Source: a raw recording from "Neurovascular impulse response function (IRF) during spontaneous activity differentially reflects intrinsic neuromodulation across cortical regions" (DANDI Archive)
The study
The authors use widefield imaging of the dorsal cortex in awake, head-fixed mice to ask whether the coupling between spontaneous neuronal activity and haemodynamics depends on neuromodulation. Pupil, whisking and body movement track arousal.

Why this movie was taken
It is one of many recordings, not chosen for what it shows, and may be uneventful. It is a baseline before injection of noradrenergic receptor blockers, for comparison with recordings after it; no stimulus or drug is given. Female Thy1-jRGECO1a mouse with an implanted cannula; metadata also list GRAB_NE, but no such panel is shown. Window over one hemisphere, anterior up, possibly rotated or mirrored. Left: population neuronal calcium (jRGECO1a, -6.0 to +6.7% dF/F). Right: total haemoglobin, i.e. blood volume, from reflectance (-2.7 to +3.2 uM). Grey is each pixel's clip median; brighter is more. Single cells are not resolved. The 54 s excerpt of a 10 Hz recording has 181 frames, 0.3 s apart; alternate haemoglobin frames are interpolated. Images are smoothed; fluorescence is corrected for haemoglobin absorption, but vessel artefacts can remain. No scale. Pupil is 18-25% of eye diameter (recording median 28), except 28% at 46-48 s.

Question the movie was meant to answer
How do spontaneous calcium and blood volume vary across the cortex and over time, and how, if at all, are they related?

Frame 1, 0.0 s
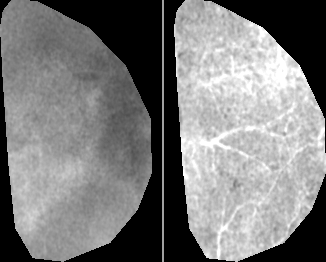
The dorsal cortex of one hemisphere is being watched as a coupled neuron-vessel system. Excitatory neurons, mainly pyramidal cells under Thy1, carry jRGECO1a, so each patch reports pooled spiking and synaptic calcium in cell bodies and neuropil. In other work, active neurons, interneurons and astrocytes relax arteriolar smooth muscle, and blood volume rises about a second or more later. Noradrenaline from the locus coeruleus can alter both sides: it changes cortical excitability and also contracts vascular smooth muscle directly (PMC12516802). The recording asks how closely the two signals follow each other when nothing is imposed.

At this moment arousal is probably low, since the pupil is below the recording median, although the accelerometer (2.9 mV) shows that the animal is not motionless. Calcium is uneven and modest: posteromedial cortex (taking the straight edge as the midline) sits somewhat above its median, while a lateral strip, perhaps somatosensory, sits below. Blood volume is instead raised almost everywhere, most strongly along branching surface vessels and in an anterolateral patch, including over the calcium-poor lateral cortex. The vessels stand out because their blood content is above their own median, which suggests dilated pial arteries, though veins cannot be excluded. This mismatch could be the delayed result of activity before the clip, or vasomotion, a pressure pulse or neuromodulatory tone; one frame cannot separate these.

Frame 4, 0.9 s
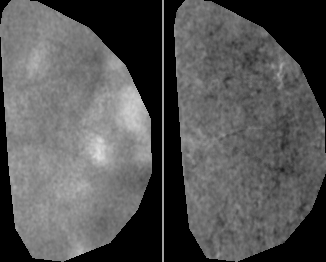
Blood volume collapses across the whole hemisphere while calcium activity breaks into brief local bursts. Total haemoglobin drops from well above its median to below it within 0.9 s. By 0.6 s the anterior and lateral tissue is already below median, while the branching surface vessels, which started higher, still stand out and fade only by 0.9 s. The raised volume at the start was therefore transient. Its breadth suggests a shared cause, such as arteriolar muscle re-tensing after a dilation or a pressure change with movement or breathing. The fall is fast for passive venous emptying, and interpolation limits its timing to about 0.6 s.

Neurons meanwhile activate in patches: a central-lateral focus at 0.6 s, then at 0.9 s a compact focus just posterior to it, a larger one at the lateral edge and a weaker anteromedial one, probably sensory and motor areas. Blood volume is low over these active sites. That need not mean uncoupling, because any local dilation they evoke should come later.

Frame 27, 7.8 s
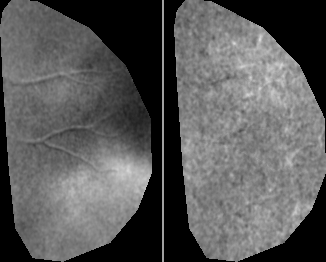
Cortical populations keep switching between local bursts and broad activation, while blood volume swings steeply up and down as a hemisphere-wide unit. The lateral area, perhaps somatosensory, fires strongly at 2.1 s while anterolateral and central cortex is suppressed, then falls quiet by 3.0 s. At 4.2 s lateral, central-lateral and anteromedial areas are active together again, much as at 0.9 s, which suggests recurrent co-activation of connected sensorimotor areas. Activity is widespread at 6.6 s; by 7.8 s lateral cortex is suppressed and posterolateral cortex, probably visual or association, is active.

Haemoglobin repeatedly crosses its whole range between measured samples 0.6 s apart: about 1 uM above median at 1.8 s, 0.9 below at 3.0 s, 1.1 above at 3.6 s, 1.2 above at 6.0 s and 0.9 below at 6.6 s. Arteriolar dilation evoked by neurons should be slower, so a pressure, breathing or heartbeat influence, undersampled here, is likely. No clear local rise follows the lateral burst. The opposed signals at 6.6 s could partly reflect imperfect haemoglobin correction.

Vessels show strong paired light and dark edges at 2.4 and 3.0 s, with opposite sign, so the brain is displaced back and forth and my earlier inference of pial dilation is weaker.

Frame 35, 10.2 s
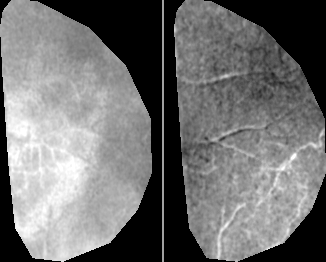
Blood volume surges across the hemisphere and then persists only in posterior cortex, a regional response that plausibly follows neuronal activity. Posterolateral neurons, active from 7.8 s, fire a strong band at 8.7 s toward the midline, and the signal is largely gone by 9.0 s. Blood volume over posterolateral cortex is already about 0.5 uM above the rest at 9.0 s. At 9.6 s haemoglobin peaks everywhere, 2.3 uM above median, with posterolateral and central-lateral tissue highest, and a vessel tree entering from the lateral edge and branching through this territory fills. By 10.2 s the shared surge is over, while posterior tissue and the tree stay about 0.9 uM above the rest. This lag of roughly 0.9 to 1.5 s after the burst suits neurovascular dilation. The tree brightens mostly without paired dark edges, so it is probably a dilating pial artery, perhaps a middle cerebral branch.

At 10.2 s haemoglobin is below median in anterior cortex, lowest near the anterolateral zone where calcium was low from 8.7 to 9.9 s. Blood volume is therefore not just a hemisphere-wide unit, as I said earlier; regional differences ride on a larger shared swing.

Posteromedial neurons, probably retrosplenial and medial visual areas, now activate; the fine vessel pattern within them is probably residual vascular artefact.

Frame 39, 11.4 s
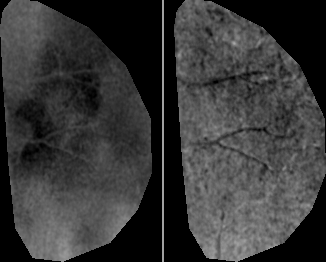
The cortex passes from a posteromedial burst, through a brief lateral one, into a broad trough of neuronal activity. Posteromedial calcium has largely decayed by 10.8 s. At 11.1 s neurons at the anterolateral edge fire strongly, with a smaller central-lateral focus, probably somatosensory. By 11.4 s calcium is below median almost everywhere, deepest in two medial patches and one central-anterior patch. Such synchronous quiet probably reflects network-wide withdrawal of excitation, as in the low-arousal states known from other work.

Blood volume falls everywhere, but unevenly, and the difference fits the recent activity. The posterior vessel tree empties mostly by 10.8 s and the anterior deficit deepens, then eases by 11.4 s. Posterior and posteromedial tissue, which fired at 10.2 to 10.5 s, holds its blood better: at 11.4 s it lies about 0.3 to 0.7 uM above the hemisphere while anterior tissue lies about 0.4 below. In absolute terms no posteromedial rise appears, so local dilation, if present, is hidden beneath a larger shared fall. The forked vessel reaching the midline, probably a draining vein, is now low in haemoglobin but stands out in calcium, suggesting incomplete absorption correction or displacement there; the broad neuronal trough ignores vessel outlines.

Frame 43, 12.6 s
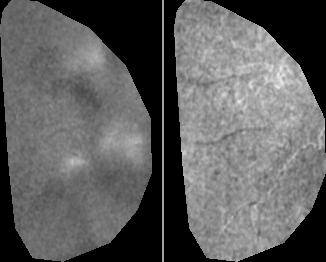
Neurons recover from the trough within 0.3 s. At 11.7 s a narrow band fires strongly from anterolateral cortex back through central-lateral cortex, perhaps across sensorimotor areas, while posterior cortex falls below its median. By 12.0 s the front of that band is quiet and weaker activity lies more medially and posteriorly, consistent with a spreading wave or with sequential activation of connected areas. By 12.6 s anterolateral, lateral and central foci are active together around a still suppressed patch. Such rapid local alternation suggests recurrent excitation followed by inhibition or adaptation.

Blood volume rises over most of the hemisphere by 12.6 s, most in anterolateral cortex. That regional excess, about 0.6 uM, is already present at 12.0 s, only 0.3 s after the 11.7 s band but 0.9 s after the anterolateral edge fired at 11.1 s, so the earlier burst is the likelier trigger and the band may prolong it. This supports activity-driven dilation on top of a shared swing. However, the posterolateral artery-like branch also stands out while nearby calcium is mostly low, so coupling there is unclear. Vessel edges at 11.7 and 12.0 s indicate renewed brain displacement, making fine vessel changes less trustworthy.

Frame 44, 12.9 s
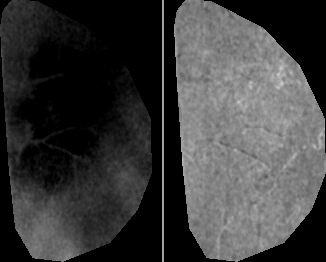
Neurons across anterior and central cortex fall almost silent together. Within 0.3 s the 12.6 s foci disappear and calcium drops to or beyond the display floor (-6%) over about a quarter of the window, far deeper than the 11.4 s trough. A medial strip and lateral cortex fall slightly less, to about -4%, and the posteriormost cortex, probably visual or retrosplenial, only to between -1 and -2%. This regional pattern argues against uniform lamp dimming. It resembles the synchronised down states known from quiet wakefulness, probably from withdrawn recurrent excitation, but body movement around this time (5.6 mV) is among the highest so far, so the cortex may instead be responding to a movement. The speed is near the limit of the indicator, whose fluorescence halves in about 0.4 s in mouse cortex (PMC4846379), so firing must stop almost at once or part of the drop is artefact.

Blood volume was not measured at this instant; it declines from 0.8 uM above median at 12.6 s, which cannot darken calcium this much through absorption. Vessels would lag anyway; coupling predicts a fall here over the next second or two.

The midline fork drops less than the tissue around it, probably because vessel pixels contain less indicator. This may also explain its brightness at 11.4 s, which I attributed to faulty correction or displacement.

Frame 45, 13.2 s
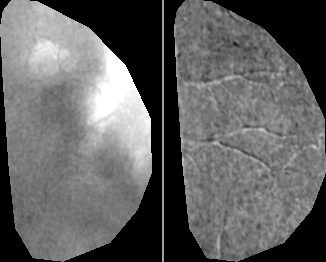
Neurons rebound from the near-silence within 0.3 s, but selectively. Anterolateral and lateral cortex, probably somatosensory, swings from at or near the display floor to its ceiling (+6.7%), and a discrete anteromedial focus, perhaps motor cortex, activates with it. Central-medial and posteromedial cortex recovers only to about its median, and posterior cortex, least affected by the silence, hardly changes. This resembles a down-to-up transition, in which cells released from quiet re-ignite together through recurrent and long-range sensorimotor connections. The single-frame depth of the silence still leaves a partial artefact possible.

Blood volume has fallen from 0.8 uM above its median to about its median since 12.6 s, most in anterior cortex, and the anterolateral patch fades. The direction fits my prediction, but the fall is too early to credit to the silence 0.3 s before; the 11.4 s trough or a shared vascular swing is likelier. It is also too small to create the calcium burst through absorption. Paired vessel edges show renewed brain displacement, perhaps from movement. Coupling would predict anterolateral filling within the next second or two.

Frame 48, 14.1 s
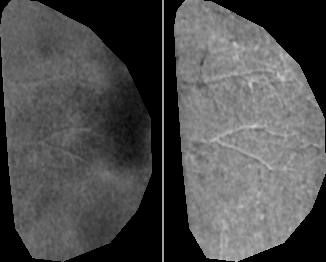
The 13.2 s burst moves through the cortex and then gives way to another broad quiet. By 13.5 s anterolateral neurons have fallen near or below their median, while the central-lateral patch just posterior, still quiet at 13.2 s, reaches the display ceiling and medial cortex also activates. By 13.8 s a weaker band lies farther posterior. At 14.1 s calcium is below median almost everywhere, deepest laterally. This order suggests a travelling wave, or relayed activation of connected areas, with inhibition or adaptation silencing cells behind it; it repeats the 11.7 to 12.0 s direction.

Blood volume climbs slightly from about its median, nearly uniformly. Anterolateral and lateral tissue is no fuller than the rest at 13.8 s or in the rise toward 14.1 s, so my local-filling prediction fails after one of the clip's strongest bursts. The fall expected after the 12.9 s silence was small and brief, if present at all. Silence and burst came only 0.3 s apart in the same tissue, so their opposite vascular effects may have cancelled. Displacement edges at 13.5 and 13.8 s make vessel changes uncertain.

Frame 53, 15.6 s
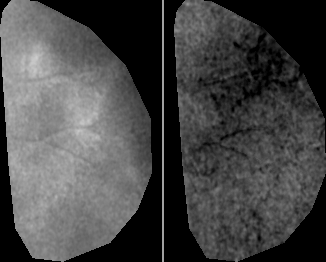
Neurons leave the quiet through a relay of local bursts into broad mild activation, while blood volume collapses. At 14.4 s a lateral-edge population fires strongly amid otherwise low activity. Firing then appears just medially, and by 15.3 s in a compact posterolateral focus together with an anteromedial one, perhaps motor cortex. By 15.6 s the lateral edge is quiet and central-lateral cortex is active, suggesting recruitment of connected areas with inhibition or adaptation behind.

Haemoglobin falls from above its median at 14.4 s to well below at 15.6 s, deepest anterolaterally, where calcium was suppressed from 14.4 to 15.3 s. This repeats the anterior pairing at 10.2 s and fits delayed withdrawal of dilation. The accompanying hemisphere-wide fall could follow the 14.1 to 14.4 s trough or be a shared vascular swing.

Less absorption could inflate the broad calcium rise, but not the anterolateral deficit. The midline fork, now low in haemoglobin, is darker than its active surroundings, which favours sparse indicator over faulty correction.

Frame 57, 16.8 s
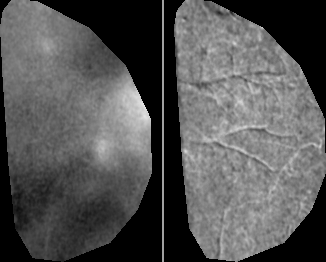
Activity shifts from a broad, mild state into strongly lateralised firing, while blood volume recovers across the hemisphere. By 15.9 s the earlier anteromedial focus has faded and a central-medial patch is active. By 16.5 s anterolateral and lateral populations take over. At 16.8 s the lateral edge, probably somatosensory cortex, fires strongly with a compact focus posteromedial to it, while posterior cortex, probably visual and retrosplenial, drops well below its median. Competing inhibition or withdrawn excitation could produce this split. Haemoglobin shows no matching regional pattern, so absorption is an unlikely cause.

Haemoglobin climbs from its trough to about or above median by 16.2 s and stays there. The rise follows the broad 15.3 to 15.6 s activation at a plausible lag, and the posterolateral artery-like branch brightens about 0.9 s after the focus there; a shared vascular rebound fits equally well. Coupling predicts lateral filling and posterior emptying next. Paired edges along the midline fork in both signals at 16.5 s point to displacement, so its brightness cannot settle my indicator-versus-correction argument.

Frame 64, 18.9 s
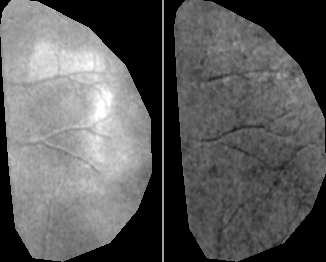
Neurons ignite the strongest burst since the 13.2 s rebound, while blood volume falls. The lateral firing fades by 17.1 s and central-lateral cortex is suppressed at 17.4 s. A small anterolateral focus then grows, and by 18.3 s it saturates the display together with an anteromedial focus, probably connected sensorimotor areas, while posteromedial cortex stays low. By 18.6 s peak firing has shifted posteriorly along the lateral edge. By 18.9 s the lateral edge has faded, a central-lateral arc is active medial to it, and anterolateral and anteromedial cortex still fires at about 4%. This again suggests a front-to-back wave or relay, but the front of the network stays or becomes active again rather than being silenced behind it, so recurrent excitation outlasts the wave here.

Haemoglobin, 0.5 uM above its median at 18.0 s, is well below by 18.6 to 18.9 s, lowest posteriorly, where the artery-like branch has emptied. That fits predicted posterior emptying, but lateral filling failed, and a shared vascular swing could explain both. Anterolateral tissue is relatively spared, perhaps early dilation. Lower absorption may inflate the broad calcium rise, but not the moving burst.

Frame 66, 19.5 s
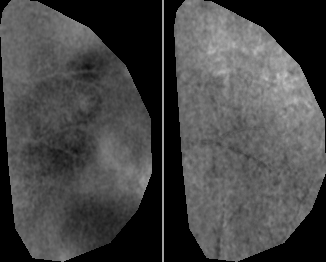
Neurons drop from the burst into a broad quiet, while anterior blood volume rises where they had just fired. By 19.2 s the anterolateral edge has quietened, leaving fading activity anteromedially and centrally and a mild rise posterolaterally. By 19.5 s that rise has reversed, and calcium is deepest below median in anterolateral, central-medial and posterior patches. A lateral band stays near median. Synaptic inhibition or adaptation after the burst probably contributes, as at 14.1 s.

Haemoglobin recovers first in anterior and anterolateral cortex, which by 19.5 s is clearly above median while the rest only approaches it. This filling, about 0.9 to 1.2 s after the 18.3 s anterolateral and anteromedial firing, is the clearest support yet for local activity-driven dilation, and strengthens the early-dilation reading of 18.9 s. A shared vascular recovery accompanies it. Rising absorption might deepen the anterolateral calcium loss, but hardly explains the posterior patch, where haemoglobin is only near median. Paired vessel edges at 19.2 s indicate displacement, though the anterior filling is broader than those edges.

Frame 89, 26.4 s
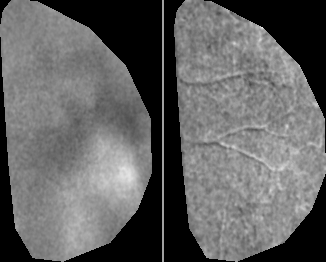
Neurons fall into a second deep silence, rebound within 0.3 s, then return to shifting local bursts. At 20.7 s anterior-central, medial and posteromedial cortex reaches or nears the display floor and lateral cortex falls almost as far; posterolateral and posteriormost areas fall least, to about -3%. This resembles the 12.9 s event, making a one-off artefact there less likely, and it comes with little body movement (2.8 mV), which suits a down state. At 21.0 s lateral and central-lateral neurons re-ignite first. By 21.9 s the lateral edge fires beside a centre that has dipped again, medial and posterior cortex is active at 22.5 s, and at 23.1 s anterolateral cortex fires one of its strongest bursts. Calcium dips again at 25.2 s, deepest anteriorly, and by 26.4 s posterolateral cortex, perhaps visual or association, is active.

Blood volume falls only about 0.5 uM by 21.0 s and is near median by 22.2 s, a weak response to so deep a silence. At 24.0 s it is raised, and anterolateral tissue is about 0.5 uM above the rest 0.9 s after its burst, a good local match. It then falls below median at 24.6 s, before the 25.2 s calcium trough, favouring an added vascular swing, and is above median by 26.4 s.

The midline fork falls less than its surroundings in both calcium drops, which supports sparse indicator there.

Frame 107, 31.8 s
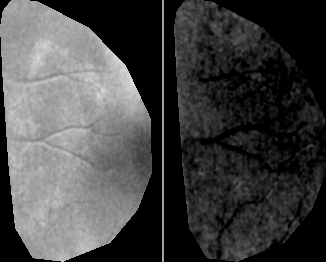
Broad neuronal activation is followed by the deepest collapse of blood volume so far. At 28.5 s lateral cortex fires strongly while posteromedial and posterior cortex is suppressed, and lateral tissue is about 0.4 uM fuller than the rest 0.9 s later. From 30.3 to 30.9 s neurons over most of the hemisphere, strongest medially and centrally, are active together. The lateral edge fires from 30.9 to 31.5 s, and by 31.8 s activity is anterolateral and anteromedial with the lateral area just behind suppressed. Body movement (5.2 mV) is high around this time while the pupil stays small, so the broad activity may accompany a movement rather than strong arousal.

Haemoglobin is low at 27.0 s, high at 28.2 s and 1.2 to 1.3 uM above median at 30.0 and 30.6 s. It then falls by about 3 uM to 31.8 s, far below median everywhere, reaching the display floor in lateral tissue and along the midline fork and a posterior tree. These vessels darken across their width, not just at paired edges, so they probably lose blood. The collapse follows activation, not a calcium trough, the opposite of simple dilation. A hemisphere-wide pressure change from breathing or movement, or diffuse constriction, could do this. Low absorption may inflate the broad calcium rise, but not the lateral deficit.

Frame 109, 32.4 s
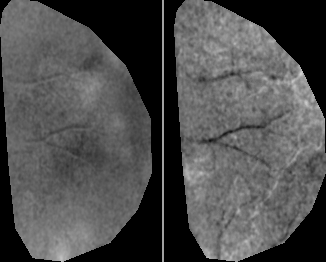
Blood refills the hemisphere within 0.6 s, and the drainage appears to lag. Haemoglobin climbs from 1.9 uM below median to about its median, too fast and too uniform for local neuronal control alone. A rebound from a pressure or constriction swing is likelier, and with haemoglobin measured only every 0.6 s, faster pulses of heartbeat or breathing may be folded into it. The posterolateral artery-like branch and fine lateral-edge vessels stand out at about the tissue level, while the midline fork is still 1 uM below median and an anterior vessel is also low. That order fits arterial refilling before venous recovery and supports calling the fork a vein, but it rests on one event. The lateral edge is about 0.3 uM fuller than the rest, which could include dilation after the firing there from 30.9 to 31.5 s.

Neurons lose the anterolateral burst by 32.1 s, leaving a deficit. By 32.4 s a weak focus lies just behind it, central and lateral-edge populations are below median, and posteriormost cortex stays mildly active. Calcium falls as blood refills, so some residual absorption is possible, but it would not create these patches. The fork's calcium now matches its surroundings although its haemoglobin is much lower, which argues against a strong absorption artefact there.

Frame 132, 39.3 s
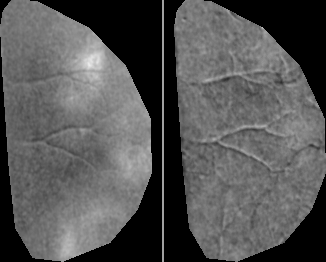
Neurons fire one of the clip's sharpest reversals, and blood volume follows in roughly the same territory. Haemoglobin is below median at 33.0 and 33.6 s, slightly above at 34.2 s and low again at 34.8 s. At 34.5 s the lateral edge fires strongly while central and medial cortex falls to about -4%; 0.3 s later that centre reaches almost +5% with anteromedial cortex, probably sensorimotor, while posterior cortex is suppressed. The swing suggests release from inhibition, or rebound, spreading from lateral to central areas, unlike the earlier front-to-back order. By 36.0 s firing has moved to the lateral edge and an anterolateral focus, and haemoglobin is raised, most in central and anterior tissue, about 0.4 to 0.6 uM above the rest. The 1.2 s lag and diffuse, vessel-free filling favour parenchymal dilation added to a shared rebound.

From 38.1 to 39.0 s a sharply bounded central-anterior patch within that burst area is silent, perhaps through local inhibition or adaptation, while a small anterolateral focus is at first still visible. The patch is mildly active again at 39.3 s. Its haemoglobin is about 0.3 to 0.4 uM below that of the hemisphere at 38.4 and 39.0 s. This suggests local coupling in both directions, although paired vessel edges show displacement. Haemoglobin is too uniform at 34.8 s to create the calcium patterns.

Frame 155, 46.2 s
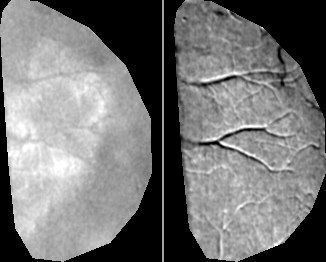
The cortex probably shifts from quiet-state local bursts into a brief arousal with movement. An anterolateral focus, probably sensorimotor, fires from 39.3 s and saturates the display at 40.5 s; the lateral edge fires at 42.6 s, medial and posteromedial cortex at 43.2 s. Most neurons are near or below their median at 45.0 s, but by 45.3 s central-lateral, medial and posteromedial populations fire, and by 46.2 s activation is widespread. Medial and posteromedial cortex, perhaps retrosplenial and limb or trunk areas, fires most, with an arc around a less active central patch, while lateral cortex lags. The pupil widens to 28%, body movement and whisking reach their highest values of the clip, and the strongest paired vessel edges indicate brain displacement, consistent with ascending neuromodulation and body-movement signals. Displacement cannot readily create these broad patches.

Blood volume is raised at 41.4 s, with anterolateral tissue about 1 uM above the rest 0.9 s after the 40.5 s burst, a clear local match, then falls by 44.4 to 45.6 s. At 46.2 s tissue haemoglobin is above median; posteromedial and posterior tissue is about 0.4 to 0.5 uM above the hemisphere, while anterolateral tissue, whose neurons were suppressed at 45.0 to 45.6 s, is about 0.8 below. Local dilation may therefore have begun, though displacement limits this reading. Coupling predicts further posteromedial filling next, unless noradrenergic constriction opposes it.

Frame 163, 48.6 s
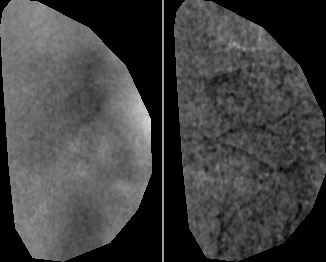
The brief arousal burst peaks, blood volume peaks just after it with the active territory fullest, and then the whole hemisphere loses blood. Medial and posteromedial neurons fire hardest at 46.2 to 46.5 s, with the arc anterior to them still active, and weaken by 47.1 s. A lateral focus fires at 47.4 s beside suppressed central-anterior cortex, medial and posteromedial areas re-activate at 47.7 s, and an anterolateral focus follows at 48.3 s. By 48.6 s only the lateral edge fires strongly. Recurrent excitation with inhibition or adaptation probably resumes as the arousal, marked by the pupil, ends.

Haemoglobin rises to 1.3 uM above median at 46.8 s, one of its highest values. Posteromedial tissue is then about 0.5 uM above the rest, and still 0.3 above at 47.4 s, roughly 0.6 to 1.2 s after firing there, so my medial-filling prediction is met. The shared level nevertheless falls below median by 47.4 s and reaches 1 uM below at 48.6 s, the territory losing its excess by 48.0 s. Noradrenergic constriction arriving after the pupil-linked arousal could cause this, but similar collapses occurred with a small pupil, so a pressure or movement swing fits equally. Falling absorption cannot explain the calcium loss.

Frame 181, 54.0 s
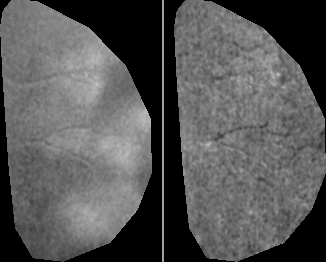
The cortex ends the clip in its earlier pattern of relayed local bursts over a blood volume that swings mostly as a whole. Anterolateral neurons fire at 49.5 and 49.8 s, at first with the lateral edge and a central-lateral patch, while posteromedial and posterior cortex falls to nearly -5% at 49.8 s, another regional silence, and recovers within 0.3 s. The lateral margin re-ignites around a suppressed centre at 51.3 s, and posterolateral cortex peaks at 51.6 s. Anterolateral cortex fires again at 53.4 s, and by 54.0 s anterolateral, central-lateral and posterior populations are active while posteromedial cortex is low.

The loss of blood after the arousal persists until 50.4 s, the longest low spell of the clip, whereas earlier collapses lasted a sample or three. This suits lingering constriction but is a single case. At 51.0 s haemoglobin recovers, with anterolateral tissue about 1 uM above the rest, 1.2 to 1.5 s after firing there. It collapses at 52.2 s, after mild broad activation and no calcium trough, and returns to about median by 54.0 s, about 0.5 uM higher anterolaterally 0.6 s after firing there. The local excesses fit delayed dilation beneath a shared swing.

Paired vessel edges at 52.2 s, weaker than at 46.2 s, show brain displacement with a smaller pupil, so displacement alone was weak evidence for arousal; pupil widening remains the better sign.

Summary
Excitatory neurons report pooled activity through jRGECO1a, and vessels supplying them change blood volume. In other work, active neurons, interneurons and astrocytes relax arteriolar muscle about a second later, while noradrenaline can alter both sides. Here, a mouse with a mostly small pupil, though not motionless, showed brief, patchy calcium bursts recurring in anterolateral, lateral, anteromedial and posteromedial cortex, probably connected sensorimotor and retrosplenial areas. Several moved posteriorly within about 0.3 to 0.6 s (11.7, 13.2 and 18.3 s), suggesting waves or relayed activation. Neurons fell nearly silent over much of the hemisphere at 12.9 and 20.7 s, and over smaller regions at 34.5 and 49.8 s, rebounding within 0.3 s. Pupil widening at 46 to 48 s, with the clip's highest body movement and whisking, accompanied strong posteromedial activation, probably arousal. Blood volume swung mainly as a hemisphere-wide unit, from high at 0.0 s to its highest at 9.6 s and deepest collapse at 31.8 s. On top of this, weaker regional filling followed local firing.

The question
Calcium varies as fast regional patches, while about 86% of regional blood-volume variance is shared by the hemisphere. Once each hemisphere average is removed, local blood volume follows local calcium: the correlation peaks at 0.35 after 0.9 s (chance below about 0.06), is positive in all nine territories examined, and appears in both halves of the clip and without vessel pixels or the frames with most displacement. Local bursts are followed by about 0.24 uM more blood and local quiet by about 0.26 uM less. Examples are 9.6 to 10.2, 15.6, 19.2, 24.0, 36.0, 41.4, 46.8 and 51.0 s. Single events still fail: no clear local filling followed bursts at 2.1, 13.2 and 16.8 s. The shared swing shows no such delayed positive relation. Instead broad calcium tended to be high 0.6 to 0.9 s after blood volume was high (0.38), and blood volume low 2.1 s after broad calcium (-0.39; chance about 0.28). Simultaneous shared signals were uncorrelated, so residual absorption is not a major explanation. One arousal episode, with no noradrenaline signal shown, cannot establish neuromodulatory dependence.

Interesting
1. Shared vascular swings outpace local control. Haemoglobin sampled every 0.6 s keeps almost no memory of its previous value (0.11), so pressure, breathing, heartbeat or movement, partly undersampled, probably contributes. In other work a shared haemodynamic component tracks pupil-linked arousal (PMC4922613), but more slowly. In a clip of the same mouse after adrenergic blockade, nearly motionless with a tiny pupil, the shared swing was slow (0.82) and followed calcium; in another mouse with a larger pupil it followed calcium within 0.3 to 0.6 s. State may therefore change the shared part more than local coupling, but these are single clips. Uninterpolated haemoglobin with respiration, heart rate and arterial diameter would test this.

2. Regional silences rebound at once and selectively. Posteriormost cortex fell least at 12.9 and 20.7 s; anterolateral and lateral cortex reignited first at 13.2 s, lateral and central-lateral cortex at 21.0 s. One came with strong body movement and one with little. These may be down states; confidence is moderate, because the indicator's half-decay is about 0.4 s (PMC4846379). Simultaneous electrophysiology and a calcium-insensitive fluorophore would separate neuronal silence from artefact.

3. Arousal filled, then emptied, the cortex. Blood volume peaked at 46.8 s, with the posteromedial territory fullest, then stayed low from 47.4 to 50.4 s, the clip's longest low spell. Noradrenergic constriction could follow local dilation, but confidence is low: one event, and shorter collapses occurred with a small pupil. Aligning many pupil dilations to calcium, haemoglobin and GRAB_NE, before and after adrenergic blockade, would test it.

